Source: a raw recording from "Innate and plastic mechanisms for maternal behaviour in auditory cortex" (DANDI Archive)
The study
The authors image calcium in excitatory or inhibitory neurons of the auditory cortex of female mice while playing pure tones, recorded pup distress calls, or calls morphed to be faster or slower. They ask how much of the cortex's sensitivity to pup calls is innate, and how experience with pups and oxytocin shape it.

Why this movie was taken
It is one of many recordings made before, at and after the onset of pup retrieval in virgin females co-housed with a mother and litter. NV39 (C57BL/6) was tested for retrieval every 12 h; this session is labelled 'First retrieval'. Tempo-morphed calls (changed interval between syllables) were played; the session name includes j1a, listed as non-prototypical. Sound times are not stored. In vivo two-photon imaging, one grey panel: a calcium indicator (name not recorded) in excitatory neurons, brighter as calcium rises with firing. About 3.9 frames/s; 59.14 s from late in the recording (raw frames 1511-1744 of 2020), clock restarted at 0. Running mean of 3 frames (0.8 s), light smoothing, fixed contrast, enlarged 1.5-fold; motion and bleaching not corrected. Scale not recorded. The excerpt was not chosen for its content and may be uneventful.

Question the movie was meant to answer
Which excitatory neurons, if any, change in brightness while morphed pup calls are played, when, and how strongly?

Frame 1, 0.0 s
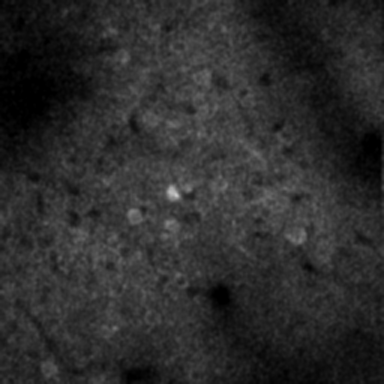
This is a patch of auditory cortex in a living female mouse, where excitatory neurons carry a calcium indicator. When such a neuron fires, voltage-gated channels admit calcium, and its soma typically brightens within a fraction of a second and fades over a second or so as calcium is pumped out. The haze between somata is neuropil, the mesh of labelled dendrites and axons, with a few thin processes running in plane. Blood vessels contain no indicator, so they probably account for the round dark hole, the thin dark line and the broad shadows cast from the surface above.

In other work, excitatory cells here respond sparsely to sound, held in check by local inhibition. The experiment asks which of them respond to pup calls with altered syllable timing as this virgin begins retrieving, when experience and oxytocin may be broadening that tuning.

At this moment most of the population appears quiet: many somata barely rise above the neuropil, some as faint rings around an indicator-poor nucleus. One compact soma is clearly brightest, and a few neighbours are moderately bright and evenly filled. These could be firing, but strong expression or indicator filling the nucleus would look the same; only change over time can separate them.

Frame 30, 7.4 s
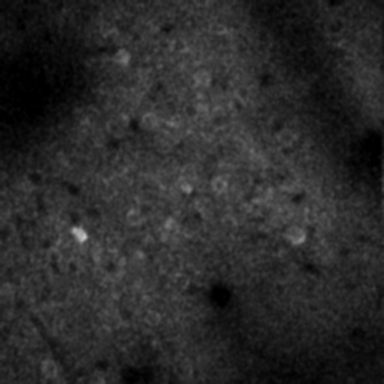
Activity has passed from one excitatory neuron to another while most of the population stays near baseline. The soma that was brightest at the start loses most of its excess signal within about 1.3 s and merges into the neuropil by 2.6 s, so it was clearing calcium after firing, not simply expressing strongly. One evenly filled neighbour fades more slowly, to a faint ring by about 5 s, while the one nearer the vessel hole holds steady. The bright cell near the shadowed edge barely changes, which favours high expression or steady calcium.

From about 4.6 s a previously dim soma further to the side flares, peaks at 5.1 to 5.9 s at more than three times its resting brightness, and has lost only half of that rise by 7.4 s. So large and slow a signal suggests a burst or repeated spikes, not one spike. A small soma beside the upper shadow brightens modestly twice, near 5.0 and 6.4 s, and the cell nearer the vessel hole rises slightly near 4.6 s as the neuropil gains a few per cent. A weak shared input is possible. The unlabelled gaps keep their place and shape, so tissue movement is an unlikely cause. Without sound times, these responses could be call-evoked or spontaneous.

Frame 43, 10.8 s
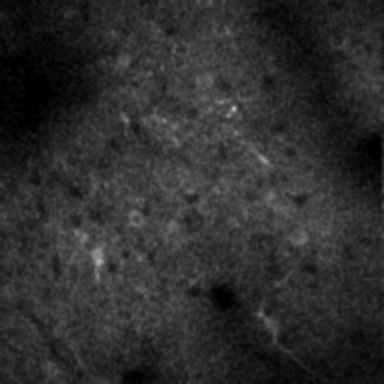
The neuron that flared is clearing its calcium, and a dendrite of another cell has become active. The soma dims steadily from 7.4 to 9.2 s and nears its resting level by about 10 s, while neighbouring rings keep their shape, which supports a real burst that has ended.

A branched dendrite beside the large vessel hole lights up at 7.9 s, peaks at 8.4 s and has lost about half of its rise by 9.2 s. Unlabelled gaps and ring-shaped somata stay in place throughout, so this is very probably calcium entering the dendrite, not tissue sliding past. In mouse motor cortex, most dendritic calcium events accompany firing of the whole cell (PMC6821494), so its neuron probably spiked.

From about 9.7 s the brain does move: the field slips sideways by less than a tenth of a soma's width and its rings and gaps lose contrast, so a small depth shift is likely too. The same branched structure brightens again by 10.8 s, now with a body-like swelling. Dendrite segments appear higher in the tissue and a soma with a descending process shows beside the faded cell. The neuropil brightens meanwhile, so movement and rising activity coincide. In other work, locomotion raises ongoing activity here (PMC10499203).

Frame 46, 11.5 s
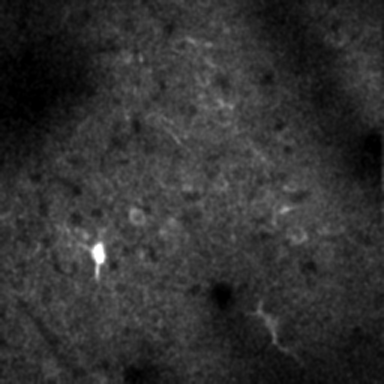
One excitatory neuron has probably fired a strong burst, even though the tissue is still moving. The soma with the descending process, only modestly bright at 10.8 s, brightens at every step to 11.5 s and reaches the top of the display range, so its true peak is hidden. Its descending process brightens with it, and a fine side branch becomes visible, as expected if spikes invade the dendrites and open calcium channels there. The ring-shaped neighbour and the nearby dark gaps stay recognisable, so a focus change alone is an unlikely cause, though it may add to the rise. Averaging over 0.8 s means the real onset could be sharper.

The neuropil in every part of the field is now more than a tenth brighter than at 9.7 s, so many dendrites and axons have probably become more active at once. The branched structure beside the vessel hole peaks near 11.0 s and is already fading, and dendrite segments higher in the tissue come and go. The plane is at its least stable here, so firing and focus cannot be separated for these weaker signals. The burst could accompany movement, a call or neither.

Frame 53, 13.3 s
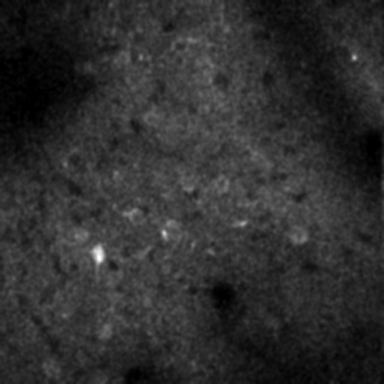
The neuron that fired the strong burst is now probably clearing its calcium. Its soma stays at the top of the display range until about 12.0 s, dims through 12.3 and 12.8 s, then rises slightly to 13.3 s at a still high level. That rebound may be a few further spikes. Its side branch disappears and its descending process fades almost to neuropil level. Thin dendrites, with more membrane per volume, can extrude calcium faster than a soma, but drifting out of the plane would look the same.

The plane remains less stable than before the movement began, and the ring-shaped neighbour changes outline. The branched structure beside the vessel hole fades smoothly to its resting level by 12.8 s, much as calcium would clear. From 12.8 s, short bright segments light up together in an arc among the central somata, a bright point appears beyond the vessel shadow, and a soma lower in the tissue starts to brighten. Several segments lighting at once would suit the branches of one active neuron, but with the tissue still moving they could also be entering the plane. They cannot be counted as call responses.

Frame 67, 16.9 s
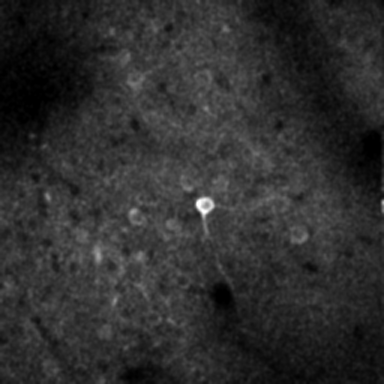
Another excitatory neuron has very probably fired a strong burst, while the earlier burster sinks toward baseline. The new cell's soma comes into view at about 15.1 s, through drift or early calcium, and is a faint ring by 15.6 s. It then brightens strongly from 16.4 s and approaches the top of the display range by 16.9 s. Nearby rings stay about as bright over that rise, so focus alone is unlikely to explain it. Its nucleus stays darker, as expected if the indicator is mostly cytoplasmic. A tapering process reaching past the vessel and a fainter side process also emerge, probably because spikes raised calcium in them. A structure cut by the edge of the field brightens together with this soma.

The earlier burster dims by 14.6 s, partly recovers with its process at 15.1 to 15.6 s, then fades; a few further spikes or a wobble in depth could explain this. A soma lower in the tissue more than doubles against its surroundings by 14.8 s and then fades, a separate transient. A branched dendrite between the burster and the vessel appears at 15.1 s and largely fades by 16.4 s, probably active, though the plane is not yet fully settled. Firing remains sparse, and its link to calls remains unknown.

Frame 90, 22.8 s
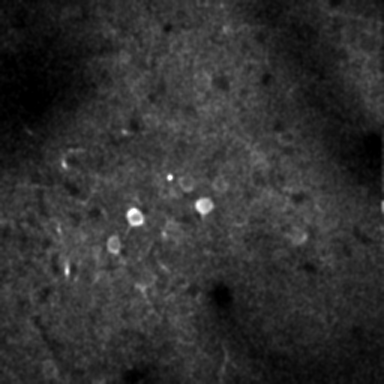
The vessel-side burster sustains high calcium for several seconds before it begins to fall, and two more excitatory neurons brighten. The burster dips near 18.2 s, sits at the top of the display range from about 19 to 21 s, and is clearly dimmer by 22.8 s. So long a plateau suggests repeated spiking, because calcium from a single burst should already be clearing. The structure cut by the field edge rises and dips with it.

Just across a small dark gap, in the place of the soma that was brightest at 0.0 s, a cell rises weakly at 20.0 s and more clearly at 21.0 to 22.0 s, then fades. A ring-shaped soma on the side away from the shadowed edge, faint until 21.5 s, flares by 22.8 s, and a smaller soma beside it brightens modestly. A bright neurite point glows for about 2 s, fades, and returns from 22.0 s, and short segments light up around the new flare.

Unlabelled gaps and familiar rings stay where they were through these changes, so the neurites are probably active, not passing through the plane. The near-synchrony around 22.8 s, with the local neuropil about a tenth brighter, could reflect a call, spontaneous activity or movement.

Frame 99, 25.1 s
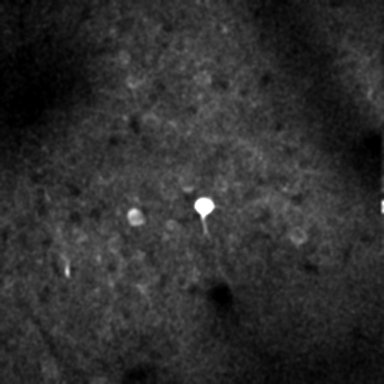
The neuron beside the vessel, which had begun to fall from its long plateau, probably fires again. Its soma rises slightly by 23.6 s and reaches the top of the display range by 24.1 s, where it stays to 25.1 s. Its process returns with it and can be followed to the vessel at 24.1 to 24.6 s, as expected if new spikes raise calcium in the dendrite too. The structure cut by the edge of the field brightens in step, as it has done since this neuron first fired. The gaps and rings of the tissue keep their pattern, so the rebound is not a return into focus.

The recently flared soma holds its calcium high until about 24.8 s before it starts to fall, and its dark nucleus evens out as it does, so it probably kept spiking for about two seconds. Its smaller neighbour fades to a faint ring by 23.6 s, a much briefer transient. The bright neurite point decays over about a second and vanishes, as calcium would clear. A second bright neurite, on the far side of the flared soma, peaks near 23.8 s and is dimming by 25.1 s with a thin thread above it, probably an active dendrite.

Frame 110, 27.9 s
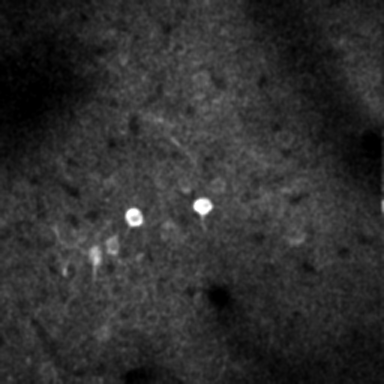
Three excitatory neurons, close together, probably fire in turn. The soma that flared at 22.8 s keeps clearing calcium until 27.4 s, then fires again, nearly reaching the top of the display range by 27.9 s. Its cytoplasm outshines its nucleus again, as expected of fresh calcium entry, and distant rings do not brighten with it.

Before that, the small neighbour that brightened at 22.8 s fires more strongly: it emerges by 26.1 s, peaks around 26.6 to 26.9 s at about three times its resting brightness and fades, a briefer transient. The vessel-side neuron stays saturated until about 27.6 s, then dips slightly as its process fades, suggesting its long spiking is easing. The structure cut by the field edge dips too.

The soma with the descending process that burst near 11.5 s, quiet until 27.4 s, reappears with its process by 27.9 s and is probably firing again; a few neurites light up near it. The brain does move briefly here: the field slips by a small fraction of a soma near 27.6 s and a distant ring shrinks to a crescent. Movement may therefore add to the weaker changes, and could itself be linked to the firing. A link to calls remains unknown.

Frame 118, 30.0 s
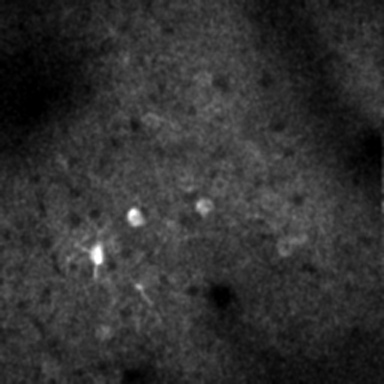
Firing passes back to the neuron that burst near 11.5 s, as its neighbours clear calcium. This soma with a descending process rises to a first peak at 28.4 s, weakens until about 29.2 s, then brightens sharply and nears the top of the display range by 30.0 s. Fine side processes emerge with it, as expected if spikes raise dendritic calcium. Nearby somata dim over those 0.8 s, so general refocusing is unlikely, though a local depth shift could add to the rise.

The neuron that had just refired saturates from 28.2 to 28.9 s, then fades. The vessel-side neuron falls steadily to a moderate glow and its process shrinks to a stub, so its long spiking has very probably ended, and the structure cut by the field edge falls with it. A soma farther below nearly triples in brightness by 28.4 s and fades over the next second and a half, a clear transient.

A short neurite lights up at 29.7 to 30.0 s where a branched dendrite glowed at about 15 s, so it is probably the same dendrite active again. The plane does wobble just then: a polygonal soma and the upper dendrite fade and a distant crescent becomes a ring. Whether calls drove this sequence remains unknown.

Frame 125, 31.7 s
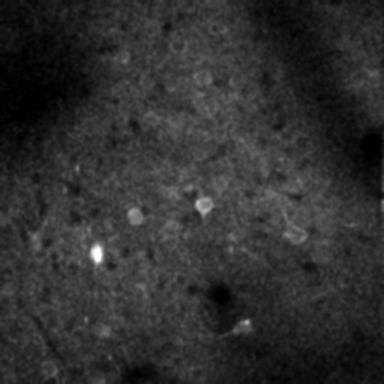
The neuron with the descending process holds very high calcium while its neighbour finishes clearing, and a cell beside the large vessel hole fires. The first soma stays at the top of the display range from 30.2 to about 31.5 s, and its bright core narrows slightly by 31.7 s, perhaps the start of decline. Its dendrites are clearest at 30.2 to 30.5 s and nearly gone by 31.5 s, probably because thin branches extrude calcium sooner than the soma. The neighbour that had refired fades steadily to a moderate, even glow, with no sign of new spikes.

Beside the vessel hole, a small soma with one process, near background at 30.0 s, rises smoothly to about three times that level by 31.5 s. It lies next to, not in, the place of the branched structure that glowed at 8.4 and 11 s. The wobble of 29.7 to 30.2 s settles as it brightens, so a calcium transient is much the likelier cause.

The vessel-side neuron, which had been waning until about 31.1 s, brightens modestly from 31.5 s, with a clear rim around a darker nucleus and a returning process stub. That is probably the start of renewed firing.

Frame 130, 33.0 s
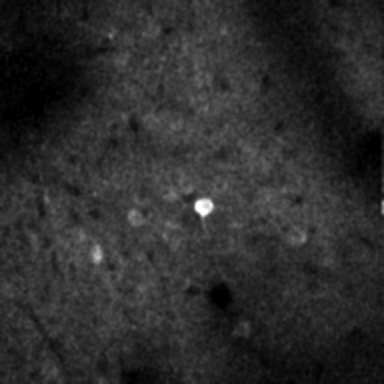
The vessel-side neuron has very probably fired another strong burst while the neuron with the descending process clears calcium. Its soma brightens at each step from 31.7 s, reaches the top of the display range by about 32.5 s and stays there to 33.0 s, with its nucleus still slightly darker than the cytoplasm. Nearby rings do not brighten with it, so the modest rise at 31.5 s was the start of firing. Its process can be traced to the vessel's edge by 32.3 to 32.8 s, probably because spikes raised dendritic calcium, then fades beyond a short stub.

The neuron with the descending process falls steadily to a moderate glow, consistent with clearance. The cell beside the vessel hole dims more gently and loses its process, also as expected of calcium clearing after its transient. The structure cut by the field edge brightens again with the vessel-side neuron, as in every earlier episode. Shared input is possible, and so is one cell's process reaching the edge; because the two lie on the same scan lines, an imaging artefact cannot be excluded. A link to calls remains unknown.

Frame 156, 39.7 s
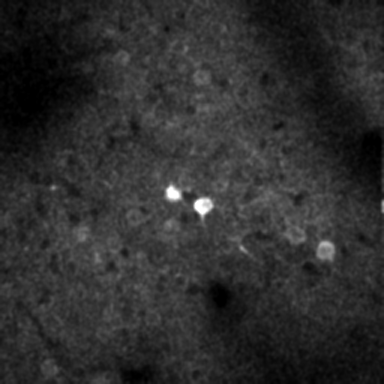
Firing spreads through several excitatory neurons while the vessel-side cell holds high calcium. The soma across the small dark gap from it, in the place of the one brightest at 0.0 s, is barely above neuropil until 37.4 s, brightens by 38.7 s and reaches the top of the display range by 39.7 s. Nearby rings do not brighten in step, so a strong burst is very probable. The vessel-side neuron dips near 34.3 s, recovers by 36.1 s and stays high, which suggests renewed spiking more than slow clearance.

Between 33.5 and 34.6 s an arc of short neurites and a bright point light up together, in the same places as the arc seen near 13 s, and the neuron with the descending process, its neighbour and a lower soma brighten again. The tissue pattern is at its usual best match then, so this is probably a brief shared episode of dendritic and somatic activity, not a depth shift.

The cell beside the vessel hole fires again at 35.6 to 38 s, and the small soma of 26.6 s brightens at 36.9 to 38.4 s. By 39.7 s a larger soma beyond the vessel-side cell is flaring with a neurite nearby. Call-driven timing remains unknown.

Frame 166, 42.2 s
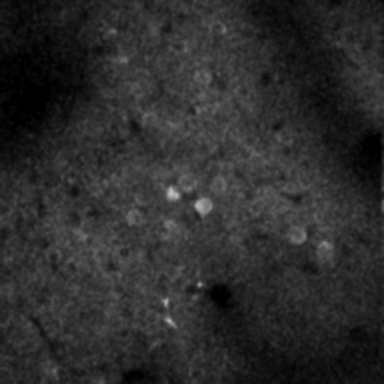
The two adjacent bursters are clearing calcium, after a brief transient in a third excitatory neuron. That third cell, the larger soma just flaring at 39.7 s, brightens to near the top of the display range by 40.2 to 40.5 s, and a short descending process emerges with it. The ring-shaped soma beside it barely changes over that rise, so this is firing, not refocusing. It then falls steadily to a blurred outline by 42.2 s as its calcium clears.

The vessel-side neuron declines first, from about 40 s, and its darker nucleus evens out by 41.0 s as cytoplasmic calcium falls. Its partner across the gap stays saturated until about 41.0 s, then drops to a moderate glow. This order suits the partner's later burst.

From 41.5 s, bright points and short neurites light up together near the vessel hole and are brightest near 42.0 s. The rings and unlabelled gaps around them match their usual pattern, so these are very probably branches of an active neuron whose soma lies outside the plane. In other cortex, such events usually accompany firing of the whole cell (PMC6821494). A call link remains unknown.

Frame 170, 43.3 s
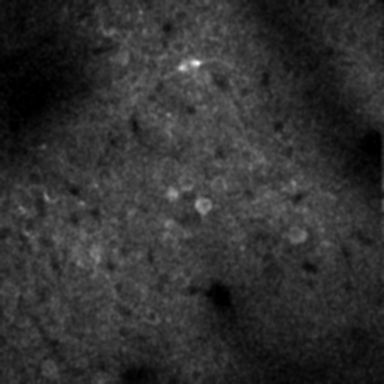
The two adjacent bursters go on clearing calcium while a very bright dendrite becomes active high in the tissue. The partner soma fades most. The vessel-side soma dims more gently, and from 42.8 s its darker nucleus shows again inside a bright rim, as expected when a mostly cytoplasmic indicator returns toward its resting distribution. The large soma that fired at about 40 s near the shadowed edge finishes clearing and sinks to its resting outline.

A pair of bright swellings with a thin curved process rises from rest at 42.8 s to nearly the top of the display range by 43.3 s. This is probably a dendrite or the edge of a soma. The neuropil around it brightens too, while the neuropil on the far side of the field barely changes, and short neurites begin to light up on the opposite flank. The rings and unlabelled gaps are as close to their usual pattern as at any time, so this is very probably a local burst of activity and not new tissue entering the plane. The neurites beside the vessel hole, active at 42 s, fade over the same second. Whether a call triggered any of this is unknown.

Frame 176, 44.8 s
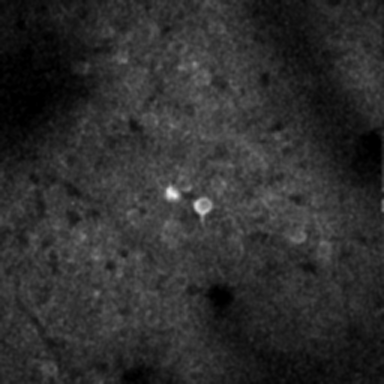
The two adjacent bursters very probably fire again, in the opposite order from before. The partner soma, near neuropil level until 43.8 s, starts to rise by 44.0 to 44.3 s and nears the top of the display range by 44.8 s. The vessel-side neuron is still dimming at 44.3 s, then brightens at 44.5 s and clearly by 44.8 s while still rising, with its cytoplasm outshining its nucleus and its process stub returning. The ring-shaped soma between them barely changes, so focus alone is unlikely. The lag of about half a second could reflect shared input, a connection or chance, and the 0.8 s averaging makes it imprecise.

Just before, near 43.5 s, the bright paired swellings peak, a beaded neurite below them lights up, and a cluster of neurites on the opposite flank glows with the surrounding neuropil. All of these fade by about 44.5 s, as calcium clears, while the tissue pattern stays stable. A short segment lower down lights at 43.8 to 44.8 s. This was a brief episode shared by dendrites across much, but not all, of the field. A call link remains unknown.

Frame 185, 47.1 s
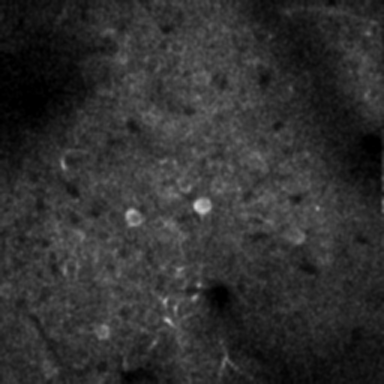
The two adjacent bursters are clearing calcium after their second joint episode, and another excitatory neuron and a set of dendrites have become active. The partner soma fades from 45.1 s and is close to neuropil level by 47.1 s. The vessel-side neuron peaks later, saturating its cytoplasm around a slightly darker nucleus at 45.1 to 45.6 s as its process reaches furthest, then dims steadily while the process shrinks to a stub. This order matches their staggered onsets.

The ring-shaped soma that fired at 22.8 and 27.9 s, faint at 44.8 s, rises at 46.6 s and clearly outshines its former level by 47.1 s, with its nucleus still darker, as expected of fresh calcium entry. A lower soma brightens at about the same time.

Branching dendrites around the vessel hole light up together from 46.6 s, in the same places as at 42 s, with a forked dendrite below and a curved segment near the upper shadow. The gaps and rings of the tissue have not changed, so these are very probably active branches, some perhaps of one neuron firing repeatedly. A call link remains unknown.

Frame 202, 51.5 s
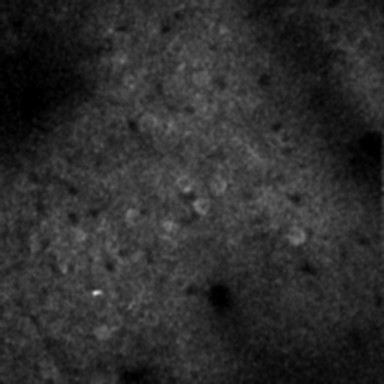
The active excitatory neurons clear their calcium, and no soma visibly starts a strong new burst. The ring-shaped soma that had begun to brighten at 46.6 s holds its modest level until about 48.4 s, then fades to a faint outline by 49.9 s, so it probably fired a few spikes over a second or two. The vessel-side neuron fades more gradually, with its stub still visible at 50.7 s, and ends at 51.5 s as a dim rim around a darker nucleus. Its slow decline could include a few extra spikes.

Smaller signals continue. The branching dendrites beside the vessel hole stay bright to 47.9 s and are mostly gone by 48.6 s. The neurite that glowed near 23.8 s brightens again, peaking at 48.4 s. A small soma inside the upper shadow rises at 48.6 s, peaks at 49.2 s and fades by 50.4 s, a weak transient in a cell dimmed by the vessel above it. A neurite point peaks near 49.4 s, and a very bright short segment, lit before at 44.3 s, emerges between 50.9 and 51.5 s. The unlabelled gaps keep their pattern, so these are probably active dendrites whose somata lie out of view. A call link remains unknown.

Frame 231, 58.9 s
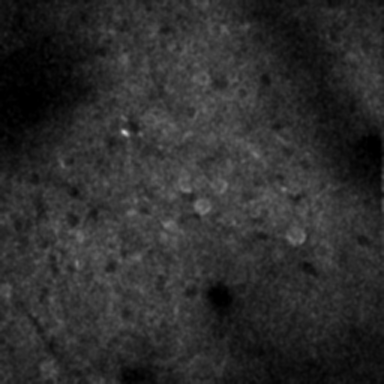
The two neighbouring bursters are probably active together again, though more weakly. The vessel-side neuron brightens by 52.7 s with its process stub, sinks to its lowest level near 54.8 s, then climbs from 55.3 s to its brightest near 57.1 s and fades to a pale ring by 58.9 s. The soma in the partner's place rises from 54.5 s, peaks at 55.8 s and is nearly lost by 57.6 s. The ring between them changes little, favouring firing over refocusing. The partner again peaks first, as at 44.8 s, but the vessel-side neuron has been active for so much of the time that overlaps by chance are expected; a link between them remains unproven.

The small soma inside the upper shadow, which fired weakly at 49.2 s, fires again from 55.6 to 57.6 s. The bright short segment is gone by 52.2 s. Near 58.4 s the field slips sideways for about half a second, as in a brief movement, and a bright neurite high in the tissue appears at the same time. That point also lit at 34.6 s, so it is probably an active dendrite, though movement may have helped reveal it.

Overall, a few excitatory neurons and dendrites are active repeatedly while most somata stay near baseline. Without sound times, none can be called call-responsive.

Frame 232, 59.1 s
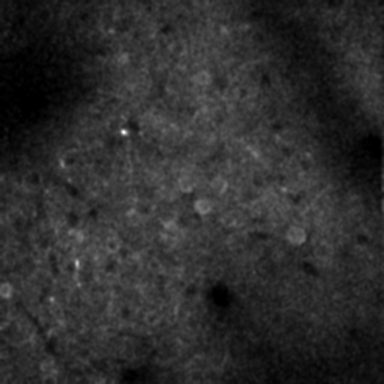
No soma visibly starts a strong burst, and the tissue has settled after the brief slip at 58.4 s. Within about a quarter of a second, a faint neurite point on the side toward the thin vessel brightens clearly and shows a beaded thread below it, probably one dendrite. A second point appears nearby, a soma cut by the field edge sharpens into a ring, and another faint ring emerges. The overall pattern of unlabelled gaps and rings is close to its usual state, so a change of plane is not needed to explain the neurite; it may well be filling with calcium. One step cannot show a rise and decay, so this stays open.

The bright neurite high in the tissue persists and is still brightening. The vessel-side neuron stays pale, with no sign of renewed firing. The excerpt therefore ends with its bursters near baseline, and any link to calls remains untested.

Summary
Excitatory neurons of auditory cortex admit calcium when they spike and then clear it, so their indicator brightens and fades. Here a small set fires strongly while most stay near baseline. The soma brightest at 0.0 s dims by 2.6 s; another flares at 4.9–7.4 s. From about 10 s the brain moves slightly, the neuropil brightens by more than a tenth and activity becomes busier. A soma with a descending process bursts near 11.5 s and again at 28–32 s and 34 s. The vessel-side neuron fires from about 16.4 s and stays high, with dips, until about 29 s. A ring-shaped soma fires at 22.8 and 27.9 s, and a small neighbour at 26.6 and 37.4 s. The vessel-side neuron bursts again from 32 to 41 s. Its partner, in the place of the soma brightest at 0.0 s, rises weakly at 21.5 s, strongly at 39.7 and 44.8 s, and weakly at 55.8 s. Brief transients occur beside the vessel hole (31.5 and 37 s) and near the shadowed edge (40.3 s). Dendrites also flash, often in the same places. By 59.1 s the bursters are near baseline. The plane shifts measurably only around 10–16 s, 27.6 s, 30 s and 58.4 s, so most flashes elsewhere are probably real activity.

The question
The movie answers this partly. It shows which neurons change and when: chiefly the vessel-side neuron (16.4–29, 32–41, 45.6 and 57.1 s), its partner (39.7, 44.8 and 55.8 s), the soma with the descending process (11.5, 30–32 and 34 s) and the ring-shaped soma (22.8 and 28 s). Strength is only relative: several somata exceed four times the local neuropil and reach the top of the display range, hiding their peaks. It does not show whether any responded to morphed calls. Sound times are missing, and the long, irregular plateaus fit spontaneous activity, movement-related input or call responses. Nor can one excerpt reveal an effect of retrieval experience or oxytocin.

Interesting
1. The vessel-side neuron holds high calcium for many seconds. Sustained spiking, slow clearance or an unhealthy, indicator-overloaded cell could do this. Nucleus-filled cells behave abnormally in other work (PMC9699699), but this nucleus is darker than the rim at each onset and the cell returns near rest, so overload is less likely. Confidence is moderate; targeted electrical recording during imaging would test it.

2. A structure cut by the field edge follows the vessel-side neuron almost exactly (correlation 0.94), and does so in two other recordings of this mouse (0.93 and 0.84). It could be a coupled cell or a process of the same neuron. They share scan lines, so an artefact is possible, although equally bright neurons cast no such signal. The partner's overlaps are weaker: the correlation is 0.20 here, no more than chance, and negative in the other recordings. A shifted or rotated field would settle the edge signal.

3. Groups of short dendrite segments light up together, with no bright parent soma in view, and return in the same places (13.3 and 33.8 s; 42 and 47 s). They are probably branches of neurons firing above or below the plane; local dendritic events are rarer in other cortex (PMC6821494). Confidence is moderate. Fast volumetric imaging with a calcium-insensitive second label would test it.

